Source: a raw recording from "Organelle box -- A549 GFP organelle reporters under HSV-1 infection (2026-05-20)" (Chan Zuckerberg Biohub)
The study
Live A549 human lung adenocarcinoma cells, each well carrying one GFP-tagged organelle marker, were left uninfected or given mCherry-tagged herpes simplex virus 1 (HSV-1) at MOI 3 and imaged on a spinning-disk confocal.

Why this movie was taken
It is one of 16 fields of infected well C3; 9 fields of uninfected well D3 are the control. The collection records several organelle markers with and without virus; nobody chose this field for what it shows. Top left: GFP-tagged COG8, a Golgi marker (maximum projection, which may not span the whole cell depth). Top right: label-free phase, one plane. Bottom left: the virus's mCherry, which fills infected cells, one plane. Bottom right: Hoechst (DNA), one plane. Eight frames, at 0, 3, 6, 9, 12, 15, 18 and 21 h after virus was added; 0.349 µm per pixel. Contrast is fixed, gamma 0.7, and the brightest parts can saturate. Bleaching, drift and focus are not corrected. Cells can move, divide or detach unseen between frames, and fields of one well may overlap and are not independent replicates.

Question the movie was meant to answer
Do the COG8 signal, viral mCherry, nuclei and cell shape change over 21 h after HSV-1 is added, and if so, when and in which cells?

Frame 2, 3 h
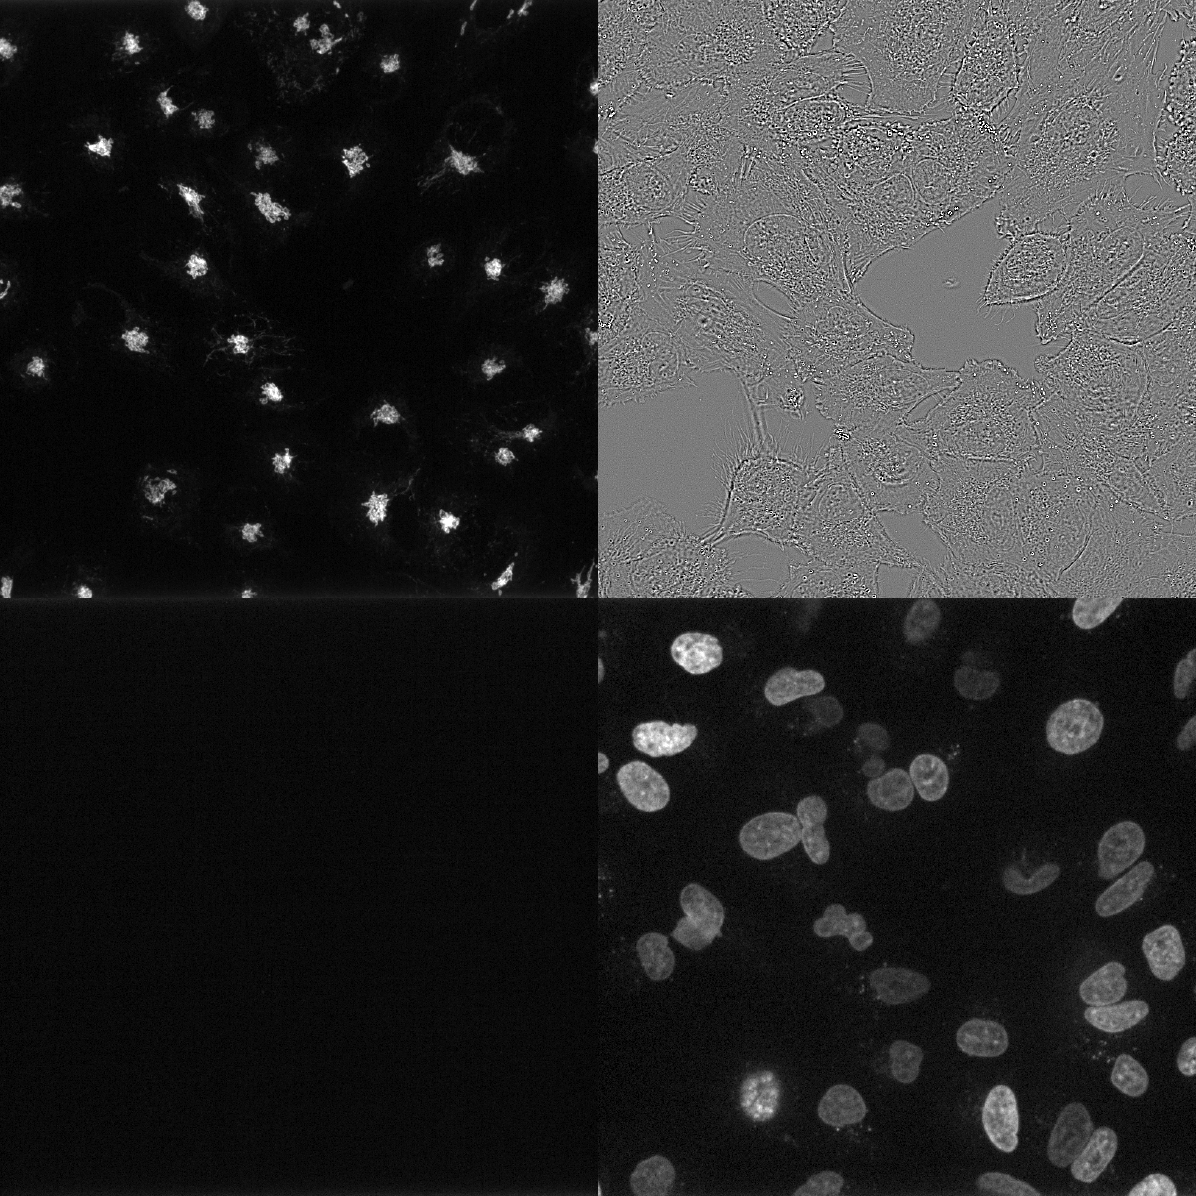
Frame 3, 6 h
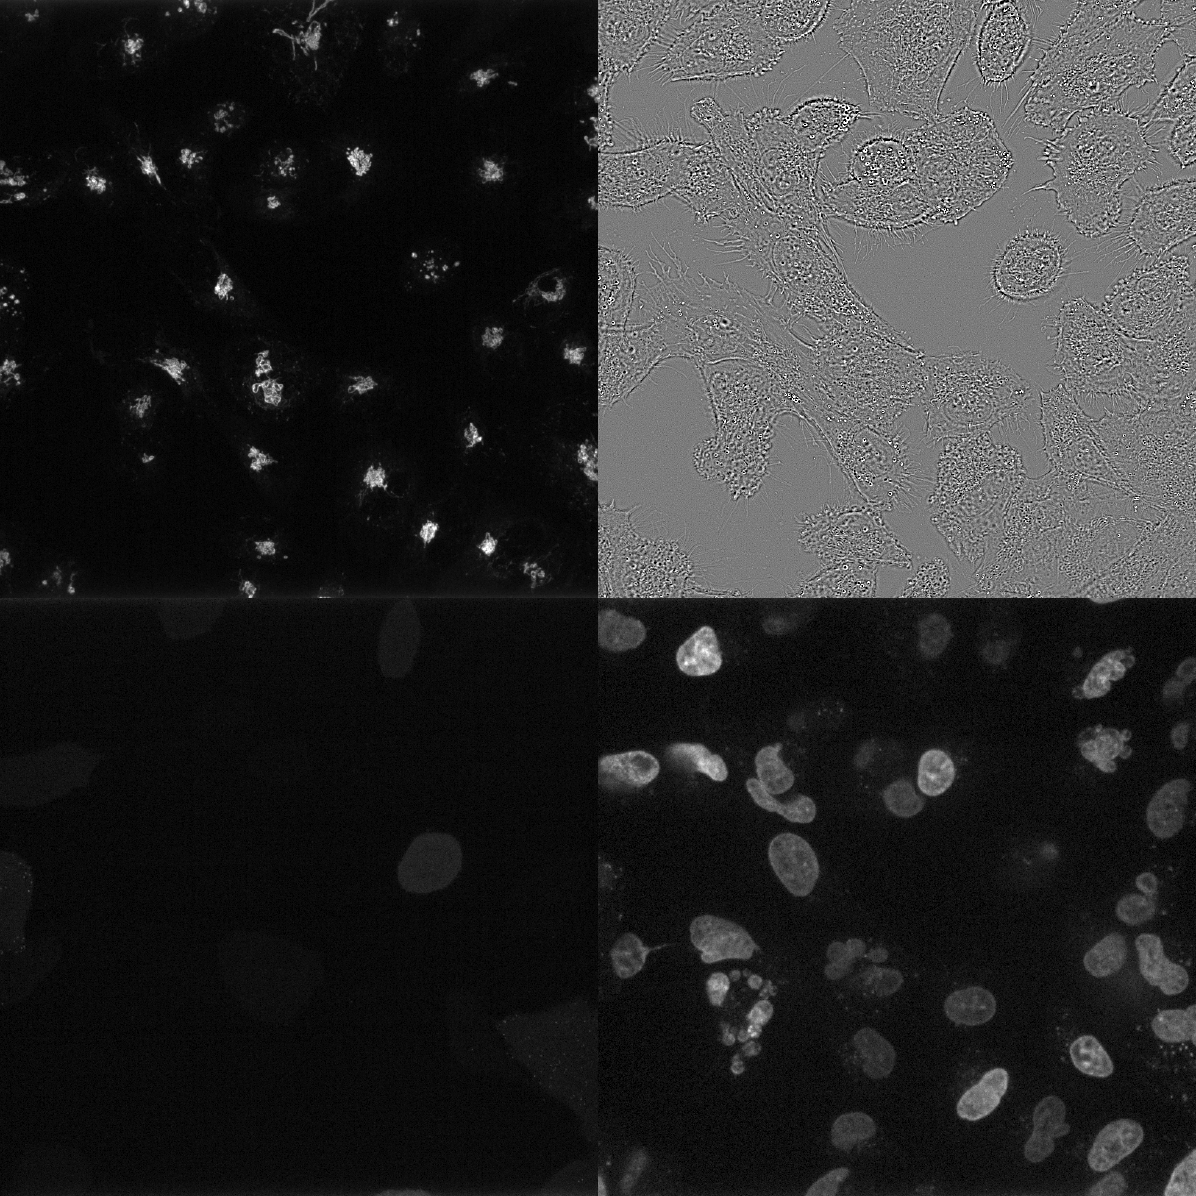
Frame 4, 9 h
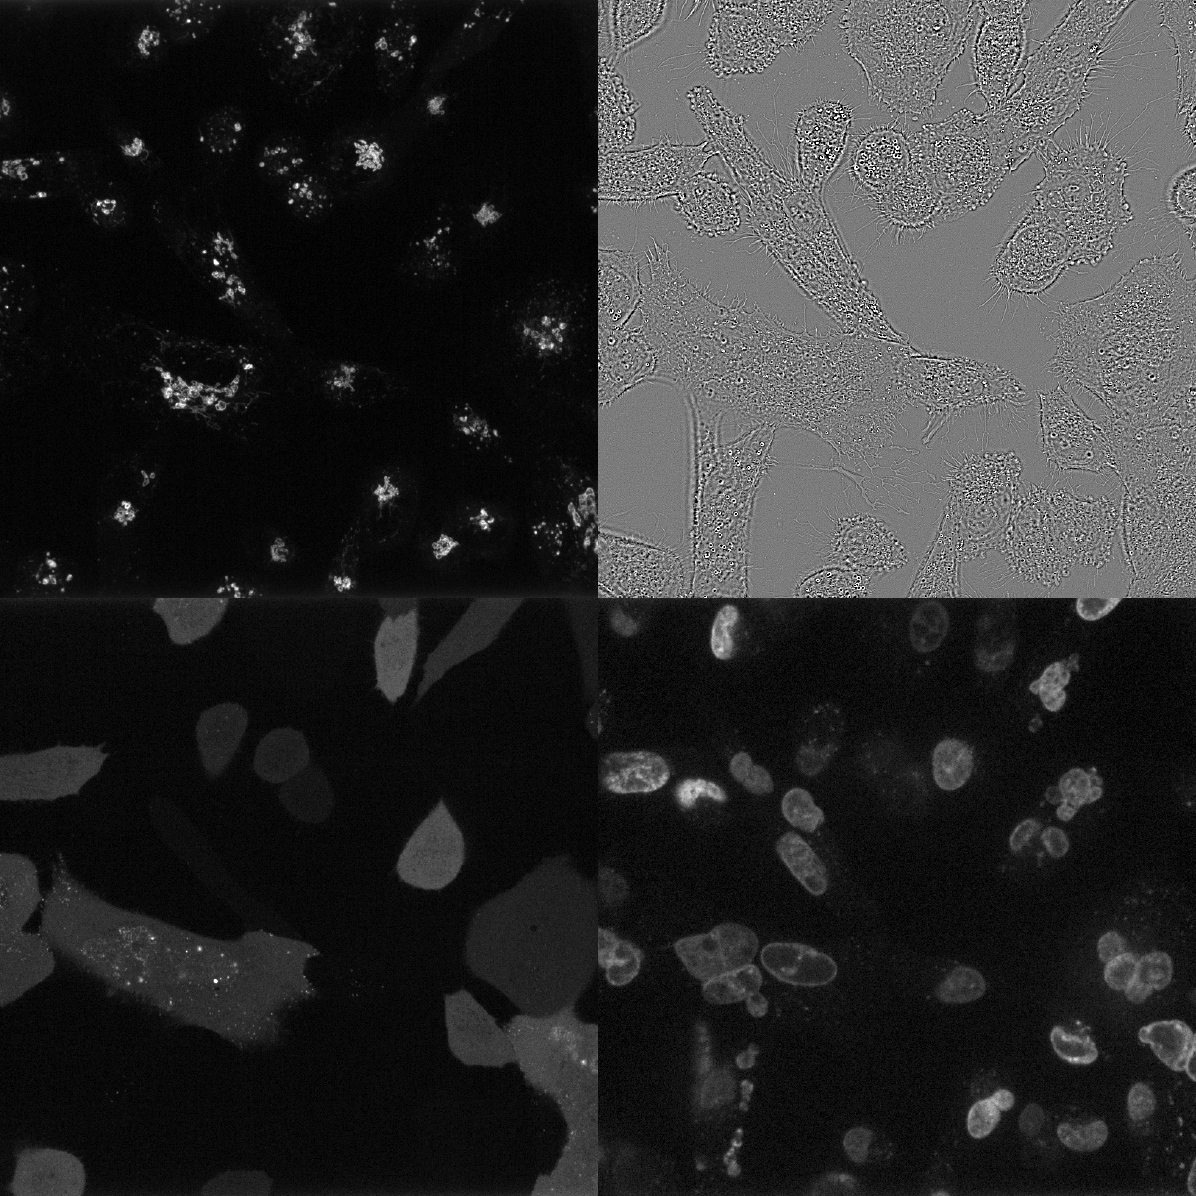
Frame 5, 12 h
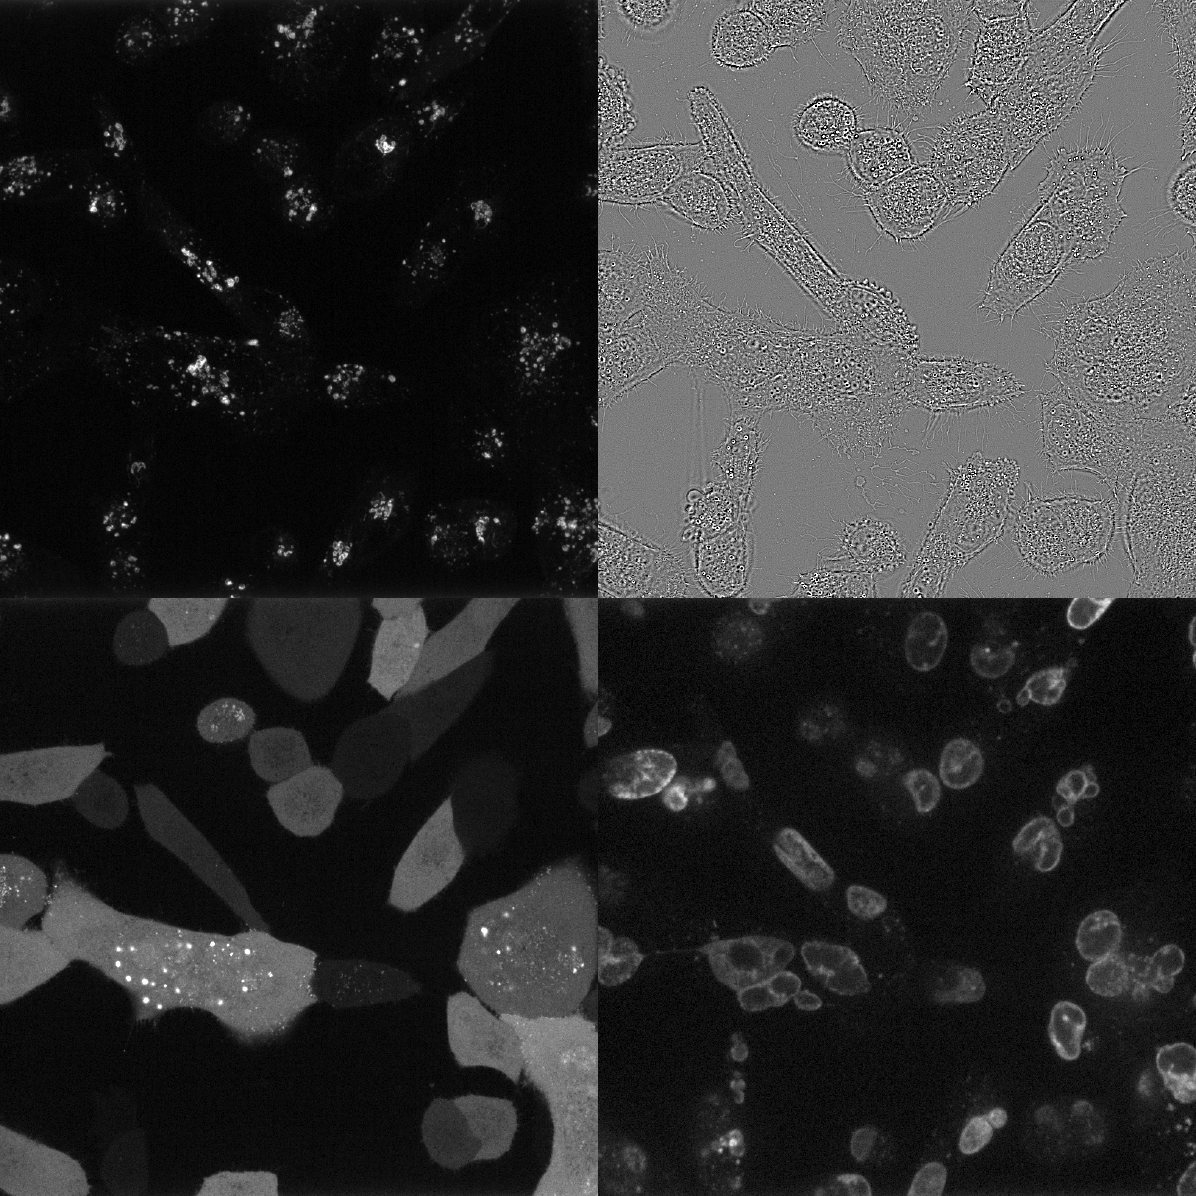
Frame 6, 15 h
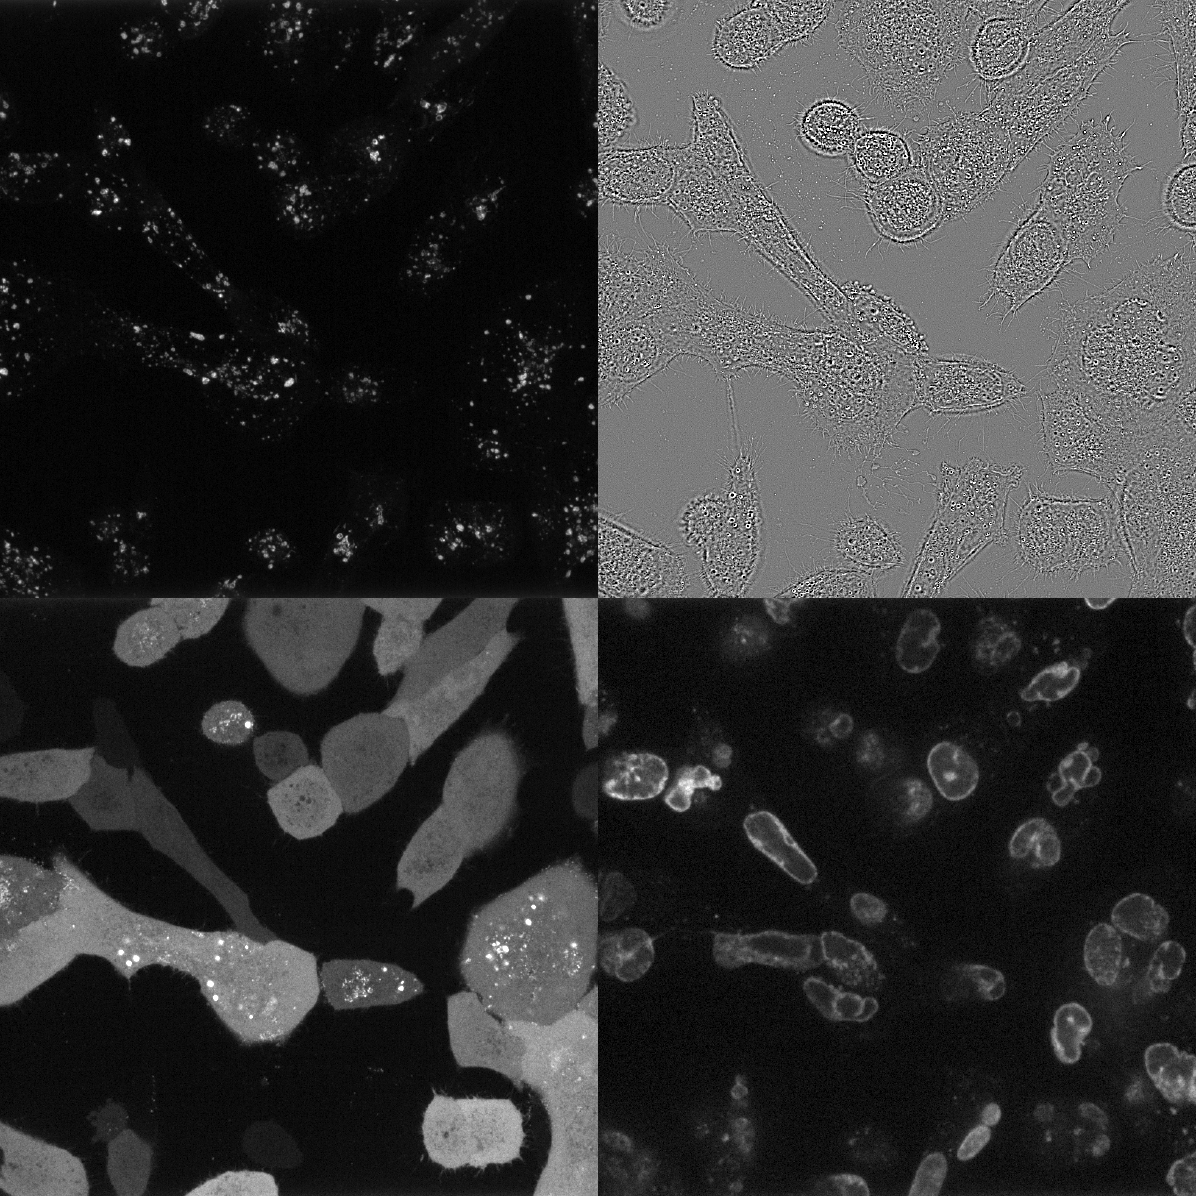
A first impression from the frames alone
A thin Hoechst thread links nuclei of the left multinucleated area and may be a chromatin bridge older than the suspected fusion. Seen: at 6 h a small nucleus sends a fine Hoechst-positive line toward its larger, lobed neighbour. A similar line lies in about the same place at 12 and 15 h, running toward the clustered nuclei, and is not clear at 18-21 h. A small and a larger nucleus already lie close together here at 0-3 h. The notes do not mention the thread. Known: interphase chromatin bridges follow faulty segregation, and this field contains lobed and micronucleated nuclei. Inference: at least two nuclei of the 'syncytium' may come from one incompletely divided cell, so part of the multinucleation need not be virus-driven fusion. The thread may also have been stretched as infected cells contracted, and its disappearance could mean breakage or loss of focus. Nucleus identity across 3 h gaps is inferred.

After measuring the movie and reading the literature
DNA thread between two infected cells' nuclei
In one pair of cells in one herpes-infected field, a thin DNA-stained thread runs from one nucleus toward the other from 6 to 15 hours, is continuous in one frame and is gone by 18 hours; it is probably left from a faulty cell division before filming, but this is untested and it does not explain the nearby cluster of nuclei.

First, what could not be tested. No frame shows the division that would make these sister cells, there is no lamin or BAF label, and Hoechst is one plane every 3 h. The case is one pair of nuclei in 1 of 6 movies.

The thread itself is real. A fine Hoechst line leaves the pointed end of the left nucleus at 6 h, appears as a stub on the right nucleus at 9 h, joins the two at 12 h, and is faint in the middle at 15 h. It is absent at 18 and 21 h apart from signal beside the right nucleus. Against 1,651 other nucleus pairs, the 12 h path ranks 4th for continuity; those above it are edge glare or puncta and one ambiguous squiggle in an uninfected field. At 6, 9 and 15 h continuity is not exceptional (ranks 209, 250, 157), though mean contrast at 6 h ranks 6th. End-to-end linkage therefore rests on one frame.

An interphase chromatin bridge explains it best (about 0.75). The nuclei overlap or touch at 0-3 h, later lie 10-20 µm apart, and are pointed where the line meets them. Bridges of this kind last for hours and break under actomyosin force (PMC7347108), and bridged nuclei are distorted by tension (PMC12528419). A tail pulled from one nucleus is the main rival. 

The wider claim, that part of the multinucleation comes from incomplete division, is not supported. Each nucleus had its own compact Golgi at 0-6 h. At 6 h weak mCherry filled the left cell only, with an edge at x~60 that the thread passes. At 9 h a dip to 0.41 still separated the two bodies; the stub is seen on its right shoulder, not across it. The dip is gone at 12-15 h and a cleft is present at 18-21 h. Against my reading, mCherry was already similar on both sides at 9 h, so a narrow retained canal is possible. The other clustered nuclei gather between 6 and 9 h with no visible thread.

No comparable persistent thread was found in two infected and three uninfected fields. The detector recovers 54 of 60 synthetic threads at the 12 h contrast but 14 of 60 at +7 grey levels, so faint bridges could be missed. No role for virus can be claimed. Loss by 18 h may be breakage or focus; the nuclei were closer then, not farther apart.

No paper accompanies the record, and searches found no such bridge in HSV-1-infected cells. What remains new is a single candidate in an infected culture, useful mainly as a caution when multinucleation is read from nuclei alone.

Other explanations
(a) A nuclear tail or herniation drawn out of one nucleus by migration or infection, about 0.13. For: at 6 h the line starts at the left nucleus and fades before the right. Against: continuous to points on both nuclei at 12 h, 4th of 1,652 paths. (b) HSV-1-induced nuclear DNA blebbing (PMC13506004), about 0.05. For: extranuclear DNA early in infection. Against: blebs and spheroids at 1-3 h in the passages read; no similar thread in two other infected fields. (c) Debris, fibre, bleed-through, scan artefact or chance row of Hoechst puncta, about 0.05. For: puncta and edge glare produce high-ranking paths elsewhere, and the 12 h line is beaded. Against: thin line in successive frames that changes angle with the nuclei, pointed nuclei, no GFP counterpart. (d) Other, about 0.02; a division of this pair after 0 h is unlikely, both being interphase at 0, 3 and 6 h. Loss by 18 h: breakage or focus, undecided; nuclear spacing was smaller, not larger, at 18 h (12.8 vs 19.9 µm), which speaks against simple overstretching at that frame. Cytoplasms: fusion at 9-12 h, overlap of intact cells, or a retained canal; the later cleft favours overlap or an incomplete junction, the equal mCherry favours exchange. Undecided.

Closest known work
Nearest: PMC7347108 (opened, passages). Interphase chromosome bridges persist (median about 10 h), lengthen as cells move, and break through actomyosin force. Same: thin DNA link between separated interphase nuclei, seen for hours, then gone. Differs: induced bridges, uninfected cells, GFP-BAF, bridges of about 100 µm or more before breaking; here 10-20 µm, Hoechst only. Left as new: one candidate bridge in HSV-1-exposed A549 cells whose viral reporter starts at different times. PMC12528419 (opened, passages): bridged daughter nuclei distorted under tension; same pointed nuclei, no virus. PMC13743039 (opened, passages): C. elegans lem-3 bridges leave sister cells as a binucleate syncytium; closest to the reader's idea. PMC13506004 (opened, passages): HSV-1-induced nuclear DNA blebbing, no inter-nuclear thread in the passages read. PMC5378911 (abstract only): chromatin marginalisation in HSV-1 infection. Searches for bridges in HSV-infected or A549 cells gave no match; absence from this search is not proof.

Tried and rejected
Loose ridge detector: over 100 hits, mostly puncta and edges; tightened. The 3 h trace ran between touching nuclei and was discarded. Path test against 1,651 pairs: clear for continuity at 12 h only. Uninfected 21 h squiggle in D3_4 checked: single frame, rounded nuclei, ambiguous. Integrated Hoechst not used for ploidy: one plane, touching nuclei, falling signal. My earlier wording that the 9 h thread crosses the mCherry gap was too strong and is withdrawn. Processing: Hoechst is one plane, not a projection or average, so overlap of depths by projection cannot make the line; out-of-plane segments can hide it. The downsizing, gamma 0.7 and my smoothing raise the visibility of faint signal but do not draw a line between nuclei; the black-point clipping could cut faint parts. The 3 h gaps could hide division, breakage or exchange of nuclei. GFP is a maximum projection, so the separate Golgi sites have no depth.

